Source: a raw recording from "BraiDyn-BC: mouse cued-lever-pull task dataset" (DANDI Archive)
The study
The collection pairs wide-field cortical calcium imaging with behaviour while water-restricted, head-fixed mice learn over 15 sessions to pull a lever with the right forelimb within 1 s of a tone and hold it for water. It asks how cortex-wide activity relates to movement and learning.

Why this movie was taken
It is one of many recordings, not chosen for its content. Awake male VGluT1-Cre::Ai162 mouse, day 12, near the session's end. Dorsal cortex through intact skull; olfactory bulbs top, visual cortex bottom, left hemisphere left. GCaMP6s in excitatory neurons reports population activity, not single cells. Left: blue-excited fluorescence. Right: blue minus violet dF/F against each pixel's 25th percentile, black -6.9% to white +36.8%; some blood-flow signal remains on vessels. 199 frames, 0-59.4 s, about 0.3 s each (9 raw frames averaged, blurring faster events); no spatial scale. Tones (0.2 s, all missed, no water): 3.9, 8.8, 13.6, 18.8, 23.4, 27.9, 32.8, 40.6, 45.4, 50.2, 55.9 s. Lever pulls: 15.0, 36.4-36.7, 52.5, 57.5-59.1 s. No licks. Load-sensor movement (session average 1): about 1 at 12-16 s, 1.2 at 24-26 s, 1.9 at 36-38 s, 3.3 from 58 s; otherwise 0.6 or less.

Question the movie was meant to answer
Does cortical activity change over the minute, where, and is any change timed to tones, lever pulls or body movement?

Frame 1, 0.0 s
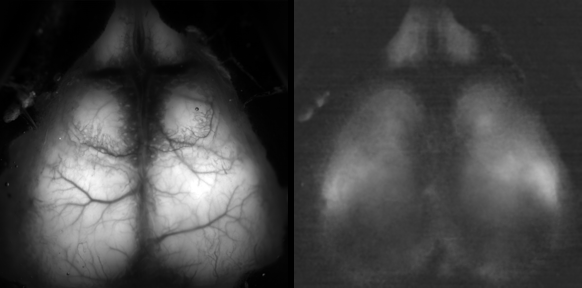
The filmed system is the dorsal cortex of an awake mouse, from frontal motor areas behind the olfactory bulbs, through somatosensory cortex along the flanks, to retrosplenial cortex at the midline and visual cortex at the back. When excitatory neurons fire, calcium enters their cell bodies and processes and brightens GCaMP6s, so each pixel pools many cells and much neuropil, with the upper layers probably weighing most. GCaMP6s decays slowly, so brief firing leaves a trace of roughly a second. Known connections through thalamus and corpus callosum tend to make the two hemispheres rise and fall together. The recording tests whether tones, right-forelimb pulls (which should engage left motor cortex) or general body movement drive these areas.

At the start, no tone or pull has occurred and body movement is low, yet the cortex is not uniformly quiet. Lateral parietal cortex, probably whisker and neighbouring somatosensory areas, is raised on both sides, more strongly on the right, with a weaker frontal patch and modest olfactory bulb signal. Retrosplenial and visual areas sit nearer baseline. This looks like spontaneous activity, or perhaps unmeasured whisking or facial movement. The raw fluorescence mainly shows expression, illumination and absorbing vessels, so its bright areas do not by themselves mean activity.

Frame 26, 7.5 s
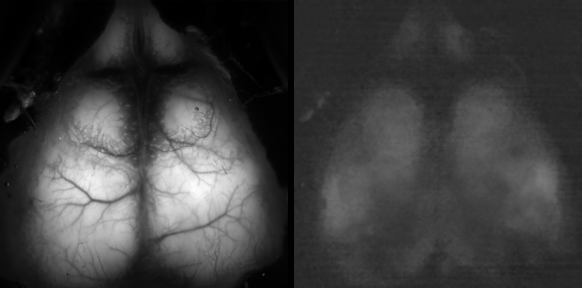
The cortex is cycling through spontaneous waves of activity, with excitatory populations in both hemispheres rising and falling together every second or two. The lateral somatosensory signal present at the start collapses by 0.9 s and surges briefly with frontal motor cortex at 1.5-1.8 s. A larger wave begins at 2.7 s, peaks at 3.3 s near 30% in lateral cortex, dips at 3.6 s and swells again at 3.9-4.2 s. Activity is low by 5.1 s, peaks again at 6.3 and 7.2 s and is fading now. The main wave starts over 1 s before the 3.9 s tone, though a tone response could add to its second swell, and the 6.3 s rise comes over 2 s after it. With no pull and little body movement, the waves are not clearly timed to a measured event, though unmeasured whisking could contribute.

The waves differ in makeup. The larger one spreads back toward retrosplenial and, weakly, visual cortex, whereas at 6.3-6.6 s frontal and lateral areas rise around a quiet medial parietal patch, so different networks are probably recruited each time. The olfactory bulbs stay raised at 1.2 s and are dim at 6.3 s, opposite to cortex, which argues against a shared brightness artefact. Falls within about a second fit calcium clearance better than slow blood flow.

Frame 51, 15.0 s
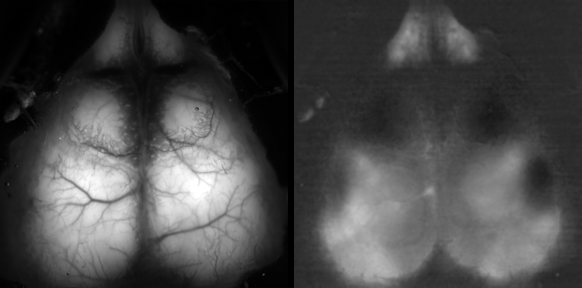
The cortex swings from a frontal-lateral pattern to a posterior one as the mouse starts moving. The weak frontal and lateral activity collapses below baseline across both hemispheres by 9.9-10.2 s, about 1 s after the 8.8 s tone, but similar falls occurred without a tone. Frontal motor and lateral somatosensory cortex rebound abruptly at 10.5 s, before the movement measured from 12 s, and strengthen and widen by 12.3-12.6 s.

From 12.9 s frontal cortex falls while medial somatosensory, parietal and visual areas and the olfactory bulbs rise. This switch begins before the 13.6 s tone, so it more likely accompanies movement or arousal; sniffing might drive the bulbs. The posterior signal and the bulbs ebb at 14.1-14.4 s, then surge again from 14.7 to 15.0 s, so the state comes in two pulses, the second as the pull begins. Frontal areas are lower still by then, with a right lateral patch suppressed more deeply than its left counterpart. Left motor cortex shows no rise of its own beyond the right side yet, though a later calcium response is possible. The midline vessel signal is probably residual blood flow.

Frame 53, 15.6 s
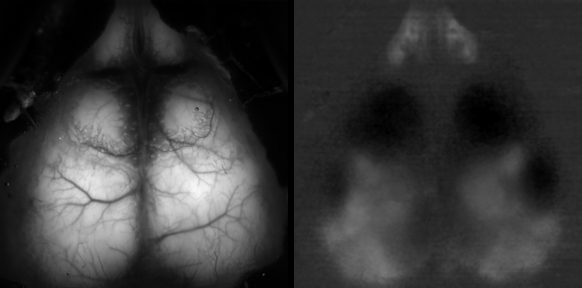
Excitatory activity is now ebbing across the dorsal cortex, and the lever pull at 15.0 s has not recruited left motor cortex. Frontal motor areas keep falling on both sides by 15.6 s, to near the bottom of the display range. A forelimb command should have begun to lift GCaMP6s on the left by now, so the delayed response I allowed for looks less likely, though a small one could be hidden by the larger bilateral fall.

The posterior pattern fades unevenly: retrosplenial and medial visual cortex drop first, while medial somatosensory, parietal and lateral visual areas stay raised. The left lateral patch now darkens too, approaching its right counterpart. Firing has probably fallen across connected areas, perhaps through reduced thalamic drive or local inhibition, and calcium is clearing. The bulbs dim as well, so a shared blood-flow or movement effect may contribute. Low dF/F means less than that area's usual signal, so my word "suppressed" does not prove active inhibition.

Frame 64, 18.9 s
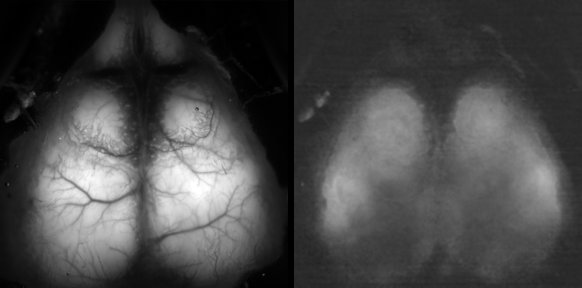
Excitatory activity in frontal motor and lateral somatosensory cortex falls to its lowest yet, then rebounds into the frontal-lateral pattern as body movement subsides. By 16.2 s both areas are at the display floor in both hemispheres, about 1 s after the pull, so left motor cortex still shows no pull response. Recovery starts by 16.8 s in anterolateral frontal cortex, perhaps its orofacial motor part, while somatosensory cortex behind stays low. The bulbs are then at their darkest, which weakens the shared artefact I suggested at 15.6 s.

By 17.4 s most cortex is near or above baseline, with the right visual area about twice as bright as the left from 17.1 to 17.4 s. Posterior activity then fades as signal extends along the lateral flank by 18.3 s. Returning excitation probably spreads through linked sensorimotor networks. The rebound began about 2 s before the 18.8 s tone, but its sharp strengthening by 18.9 s could include a tone response; the faint brightening beyond the brain is mostly light scattered from the active cortex.

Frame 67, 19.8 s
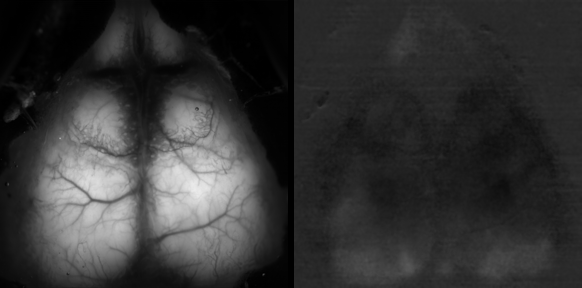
The frontal-lateral burst ends within a second as excitation shifts to the back of the cortex and then ebbs everywhere. At 19.2 s frontal motor and lateral somatosensory cortex are already fading, while visual cortex and its border with retrosplenial cortex rise on both sides. By 19.8 s most areas are below baseline, lowest in a right parietal patch, with weak visual and bulb signal outlasting the rest. Calcium is probably clearing as firing falls, but frontal signal drops from 18% to 3% in 0.6 s, steep for an indicator this slow, so residual blood flow may deepen the fall.

This repeats the front-to-back order of 12.6-13.8 s with little body movement, so movement is not needed for it, weakening my earlier link. The posterior rise follows the 18.8 s tone and could be a sensory or arousal response. Frontal-lateral activity has now fallen within about a second of all four tones. After the 3.9 s tone, however, it stayed above baseline, the fall around 13.6 s had already begun, and similar falls at 0.9 and 15.9 s followed no tone, so an ongoing rhythm remains plausible.

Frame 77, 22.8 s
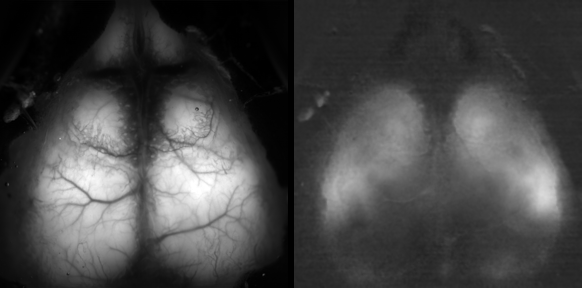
Excitatory activity builds again without any measured trigger, in two separate episodes. By 20.4 s a small lateral somatosensory focus, probably whisker or face cortex, appears on the right. By 20.7 s its left counterpart and paired frontal motor patches have joined it around a deeply low medial somatosensory-parietal zone, and by 21.0 s the left focus is the stronger. This one-sided start could reflect a whisker or face input relayed across the callosum, though averaging limits the timing.

By 21.9 s the lateral foci have faded, medial somatosensory cortex has risen and posterior cortex has fallen, so activity moves between areas rather than simply scaling up and down. Between 22.2 and 22.8 s frontal and lateral cortex surge on both sides, strongest on the right flank, while the bulbs dim.

Body movement is low and the 23.4 s tone is still ahead, so neither drives this surge; expectation or unmeasured whisking remains possible. Visual cortex stays slightly raised from 19.2 s through 21.0 s, so its signal at 20.7 s is probably a remnant of that earlier rise rather than a new one.

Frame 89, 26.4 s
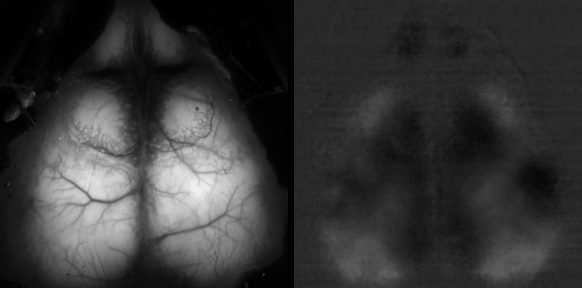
Excitatory activity shifts from frontal-lateral to posterior cortex as the mouse moves, then ebbs as the movement ends. The frontal-lateral surge is still high at the 23.4 s tone. Posterior areas and the bulbs begin to rise at 23.7 s, and by 24.0 s frontal motor cortex is falling while medial somatosensory, parietal, retrosplenial and visual areas and the bulbs are up on both sides. By 24.6 s medial somatosensory cortex, probably limb and trunk areas, stands out, brightest on the right, while the neighbouring lateral patch has dropped.

This pattern holds through 25.2 s and resembles the one at 13.8-15.0 s, also during movement. I discounted movement too far at 19.8 s: it is not required for the switch, but may sustain it through body feedback and arousal, with sniffing perhaps driving the bulbs. The tone, about 0.3 s before the posterior rise, could also contribute.

By 26.4 s medial frontal and right lateral cortex and the bulbs are low, while visual and anterolateral frontal areas stay modestly raised, so the decline is regional rather than a uniform loss of light.

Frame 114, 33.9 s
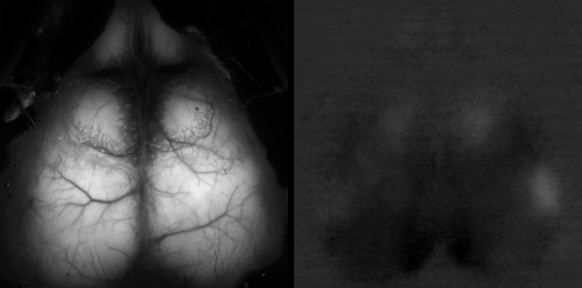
Excitatory activity keeps swinging with the body nearly still, and its pattern again changes from wave to wave. Frontal, lateral and posterior areas, along with the bulbs, are modestly raised at 27.6 s, just before the tone at 27.9 s. Most of the cortex sinks below baseline at 28.5 s, then by 28.8 s activity is confined to anterolateral frontal cortex and the adjoining flank, probably orofacial sensorimotor areas, while retrosplenial, parietal and visual cortex sit very low. Somatosensory cortex joins on both sides from 29.4 s, before most of the cortex falls quiet from 30.6 to 32.7 s, broken by a weak frontal-lateral revival at 31.8 s.

About 1 s after the 32.8 s tone, a right lateral focus is active without a clear left counterpart, together with faint paired medial frontal patches. This could be whisker somatosensory cortex engaging whisker motor areas, perhaps from left-sided whisker input. A tone response is possible, but a similar focus at 20.4 s was not closely timed to one. The frontal dip at 28.5 s fits the post-tone falls I noted at 19.8 s, but an equally deep one at 31.2 s follows no new tone, so internal rhythm or unmeasured facial movement remains the simpler reading.

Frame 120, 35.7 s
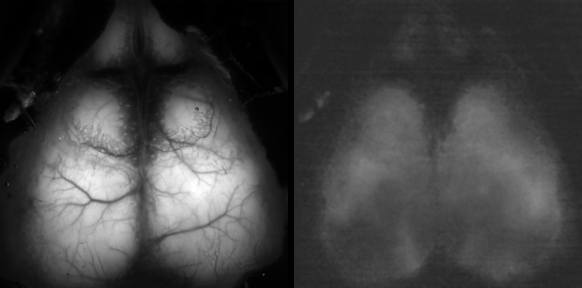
Excitatory activity recruits most of the dorsal cortex from front to back, about 2 s before the pull at 36.4 s. At 34.2 s the paired frontal patches and right lateral focus strengthen, and a faint left counterpart appears, consistent with shared input or a callosal relay. By 34.5 s the right focus has largely faded, while frontal motor and anterior somatosensory cortex rise broadly on both sides with posterior cortex still low. Activity reaches farther back by 34.8-35.1 s, strongest in left somatosensory cortex.

The wave dips at 35.4 s, then frontal-lateral activity returns by 35.7 s, now strongest on the right flank, with a left medial visual-retrosplenial strip. The left bias could reflect right-forelimb preparation or an unmeasured adjustment, but its reversal before the pull and similar surges without pulls make a specific motor command uncertain. In other mice pulling a lever unprompted, motor and limb cortex activity also builds over seconds beforehand (PMC9671502). The broad rise starts over 1 s after the 32.8 s tone, so a direct auditory response seems unlikely.

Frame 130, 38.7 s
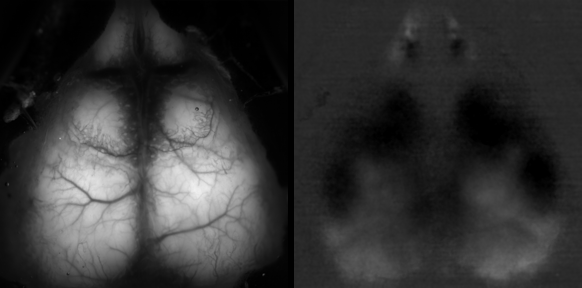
The strongest medial somatosensory activation so far accompanies the pull at 36.4-36.7 s and the body movement at 36-38 s. Frontal motor cortex is already fading at 36.3 s. By 36.6 s parietal, retrosplenial and visual areas and the bulbs rise, and by 37.2 s medial somatosensory cortex, probably limb and trunk areas, peaks on both sides near 25%. Touch and body-position feedback, with arousal, probably drive this, and sniffing may drive the bulbs. With the last tone nearly 4 s earlier, this strengthens the movement link I drew at 13.8 and 24.6 s.

The response is not specific to the right forelimb: left motor cortex falls with its counterpart, and by 37.8 s the right medial somatosensory patch is brighter. Meanwhile the lateral patches, probably whisker or face cortex, darken, right first.

By 38.7 s the posterior pattern has collapsed as movement ends, leaving frontal and lateral cortex near the display floor and visual cortex modestly raised. Firing has probably dropped, though residual blood flow may steepen the fall.

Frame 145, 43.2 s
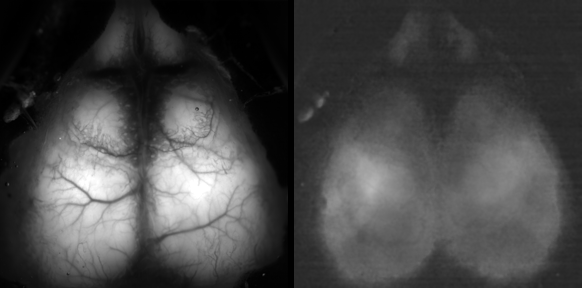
Excitatory activity recovers from the post-movement low in two broad surges, the second centred on left somatosensory cortex. At 39.6 s somatosensory cortex is at the display floor on both sides, while paired anterolateral frontal patches, probably orofacial motor cortex, are already active. The low lifts by 40.2 s, and both hemispheres rise by 40.5-40.8 s, around the 40.6 s tone. A sensory or arousal response could contribute, but recovery had begun earlier.

Frontal cortex drops back to baseline by 41.4 s, 0.8 s after the tone, in line with the falls I noted at 19.8 s, and the anterolateral patches reappear at 41.7 s as visual cortex sinks deeply. A left medial somatosensory patch, probably limb or trunk cortex, then stands out by 42.6 s with a fainter right counterpart, and strengthens to 23% within a wider rise by 43.2 s. With no pull and little body movement, right-sided touch or a small posture change is possible, as is spontaneous activity.

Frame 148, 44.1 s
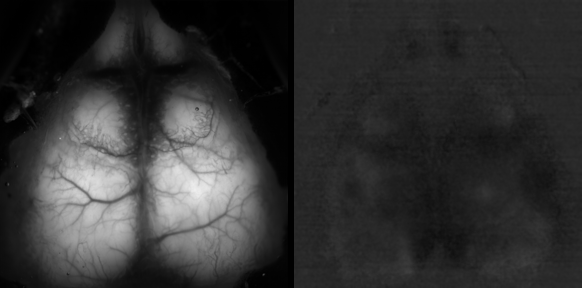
The somatosensory surge ends without any measured trigger, and frontal cortex leads the decline. Frontal motor areas fade by 43.5 s while medial somatosensory cortex stays raised on both sides. The left patch, probably limb or trunk cortex, loses much of its lead over its right counterpart, so the left bias I noted was brief and probably lay within a bilateral network event.

By 43.8 s these patches weaken and the bulbs turn dark, while a left strip at the medial visual-retrosplenial border still stands out. By 44.1 s retrosplenial cortex and a right lateral patch are below baseline, with only faint anterolateral frontal, right somatosensory and visual signal left.

Excitatory firing has probably dropped across linked areas, letting calcium clear: medial somatosensory signal falls from about 19% to baseline in 0.9 s. With body movement low and the next tone over 1 s away, this supports an internal rhythm, though unmeasured whisking remains possible.

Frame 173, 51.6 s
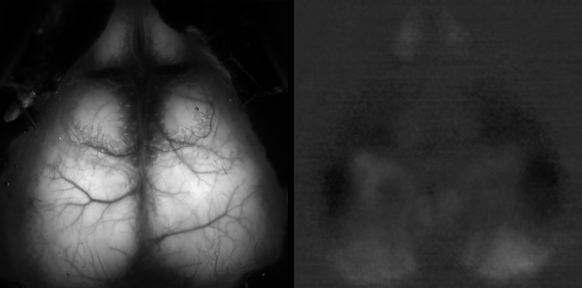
Excitatory activity passes through contrasting bilateral networks with little body movement and no pull. Frontal, retrosplenial and lateral cortex rise by 45.3 s around a lower medial somatosensory-parietal zone, as the 45.4 s tone arrives. Frontal cortex dips to baseline at 45.9 s, but by 46.5 s frontal motor cortex and the lateral flanks, probably orofacial and whisker areas, are strongly active while posterior cortex is very low. A post-tone frontal fall can therefore be over within about 1 s.

After a near-baseline lull at 48.0 s, frontal and lateral cortex surge briefly at 48.3 s. By 49.2 s medial somatosensory cortex and a thin medial frontal band are raised, before the 50.2 s tone, while anterolateral frontal cortex is low. Frontal areas therefore do not act as one unit. The wider rise at 50.4 s could include arousal by the tone.

By 51.6 s the lateral patches are deeply low, while visual cortex, stronger on the right, and the bulbs remain raised. This partly resembles the posterior movement pattern without measured movement, though medial somatosensory cortex is near baseline, favouring internal state or unmeasured facial movement. Left motor cortex shows no rise 0.9 s before the next pull.

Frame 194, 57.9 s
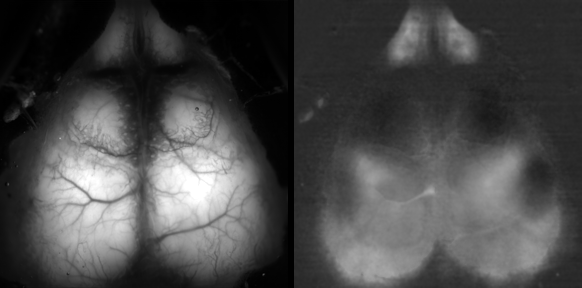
Excitatory activity rises, crashes and rebuilds before a strong posterior state accompanies the long pull starting at 57.5 s. As the 52.5 s pull is made, frontal motor and lateral cortex jump from baseline to about 12% on both sides within one 0.3 s step. The two frontal areas rise equally, so even this pull-timed response shows no left motor bias, and similar surges occur without pulls. Signal spreads backward by 52.8 s as the front fades. By 53.7 s frontal and lateral cortex reach the display floor. Anterolateral frontal cortex recovers first, at 54.6 s, and the bilateral frontal-lateral pattern is established by 55.2 s, before the 55.9 s tone.

Medial somatosensory, visual and bulb signals rise modestly at 56.1-56.4 s, and visual cortex and the bulbs lead by 57.3 s, before the pull, so arousal, preparation or a tone response may contribute. By 57.9 s medial somatosensory, parietal and visual areas and the bulbs are high, while both frontal motor areas and the right lateral patch are low. Limb feedback and arousal probably strengthen this recurring movement pattern, with sniffing perhaps driving the bulbs. The bright vessels probably reflect residual blood flow or motion.

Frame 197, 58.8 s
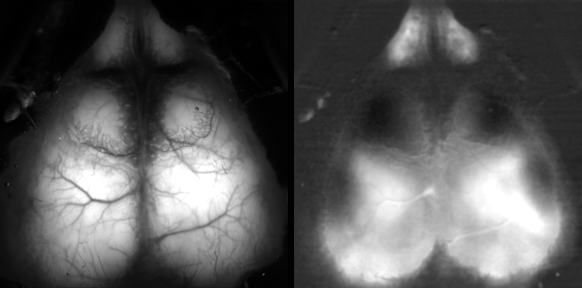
Sustained pulling and strong body movement accompany the highest posterior excitatory activity of the recording, exceeding that at the 36.4 s pull. Medial somatosensory cortex, probably limb and trunk areas, parietal and visual areas and the bulbs climb together from 58.2 s on both sides, as load-sensor movement averages over three times its session mean. By 58.8 s the right side reaches the display ceiling along a band from somatosensory cortex toward lateral visual areas, and the raw fluorescence brightens there too; visual cortex itself is no stronger on the right.

Limb touch, body-position feedback and arousal probably sum here, with calcium accumulating because GCaMP6s decays slowly. The right bias is opposite to that expected from the right forelimb, so left-limb bracing or whole-body struggling is more plausible. Both lateral frontal areas stay low, the left at least as low as the right. A rise at the back edge of motor cortex, perhaps spill from somatosensory cortex, is weaker on the left, so even a long pull gives no left-sided motor response.

The vessel signal fades at 58.2 s and returns, too fast for blood flow alone; slight motion may contribute.

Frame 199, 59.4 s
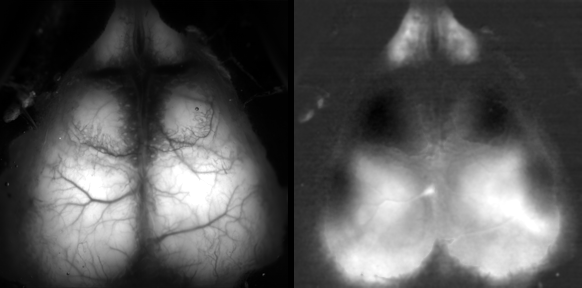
Excitatory activity in posterior cortex passes its peak as the long pull ends at 59.1 s. Medial somatosensory cortex holds its high level at 59.1 s, then dims on both sides by 59.4 s, leaving the strongest signal in a right band toward lateral visual cortex. Visual areas stay high and the bulbs fade only slightly. Limb-related input may be falling while arousal and body feedback sustain the rest, although movement is measured only as a 2 s average here; slow GCaMP6s decay also prolongs the signal.

Both lateral frontal areas and the lateral patches, probably whisker or face cortex, darken further. Left motor cortex is at least as low as the right, so neither holding nor releasing the lever visibly recruits it.

Over the minute, the posterior pattern most consistently accompanies body movement, averaging about 16% against 3% otherwise, but weaker versions occur without it. Frontal-lateral waves begin without any measured event. Frontal activity does tend to drop within about a second of a tone, but it falls this way between tones too, so internal state or unmeasured facial movement remains the likelier driver.

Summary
Dorsal cortex works here as linked bilateral networks whose excitatory firing, reported by GCaMP6s, swings between patterns every second or two. In the frontal-lateral pattern, frontal motor and lateral, probably whisker and face, cortex rise together (3.3, 12.3, 18.9, 22.8, 46.5 s). In the posterior pattern, medial somatosensory, parietal and visual cortex rise, usually with the olfactory bulbs, while frontal and lateral areas fall (12.9-15.0, 24.6-25.2, 37.2, 57.9-59.4 s). Widespread lows separate many waves (10.2, 16.2, 44.1, 53.7 s), and recovery often begins in anterolateral frontal cortex (16.8, 39.6, 54.6 s). The strongest posterior state accompanies the long final pull and vigorous movement; at 59.4 s it remains high while both lateral frontal areas are very low. Thalamic and callosal connections probably coordinate the hemispheres; in other mice, matching fluctuations of the two barrel cortices are strongest in quiet wakefulness and weaken during whisking (PMC8253780). Body feedback and arousal probably strengthen the posterior state. Light outside the brain follows cortical activity, as scatter should, and residual motion is very small; uncorrected blood flow remains the main doubt about the steepest falls.

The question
The movie answers partly. Activity clearly changes across both hemispheres, as 18.9, 44.1 and 59.4 s show. Body movement has the best link: posterior signal averages about 16% during the movement periods (12-16, 24-26, 36-38 and 58-60 s) and 3% otherwise. Weaker or partial versions at 19.2 and 51.6 s occur without it, and the last rise begins before the pull. For tones, the evidence is weak: frontal signal averages about 5% lower 0.6-1.5 s after a tone than just before it, slightly more than chance predicts, but tones often arrived when it was already high, and similar falls occur between tones. Pulls show no left motor bias: frontal cortex rises equally on both sides at 52.5 s and is falling or low at the other three. The view can show a right-forelimb response, because in another trained mouse of the dataset left medial somatosensory cortex rises more than right after pulls. Few pulls, no rewarded trials, overlapping movement and 0.3 s averaging prevent separating cause from coincidence.

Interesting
1. Frontal motor and lateral cortex darken as posterior cortex brightens during movement (37.8, 59.4 s), whereas at rest frontal and posterior signals tend to rise together. This could mean local inhibition or withdrawn thalamic drive, though blood-flow correction might contribute. I am confident of the opposition, not its cause. Interneuron imaging, electrophysiology and calcium-insensitive GFP controls could test it.

2. Somatosensory-parietal activity is stronger on the right during the long right-forelimb pull (58.8 s), perhaps because the left limb braces or the whole body struggles. Confidence is moderate in the bias and low in the explanation. Tracking both forelimbs, or moving the lever to the left limb, could test it.

3. A right lateral focus appears before its left counterpart (20.4, 33.9 s), at 33.9 s with faint paired frontal patches; after the first, the left focus overtakes it by 21.0 s. One-sided whisker or face input might seed a bilateral wave. Confidence is low with two examples and slow sampling. Faster imaging with whisker video, one-sided whisker trimming or callosal silencing could distinguish sensory seeding from spontaneous activity.

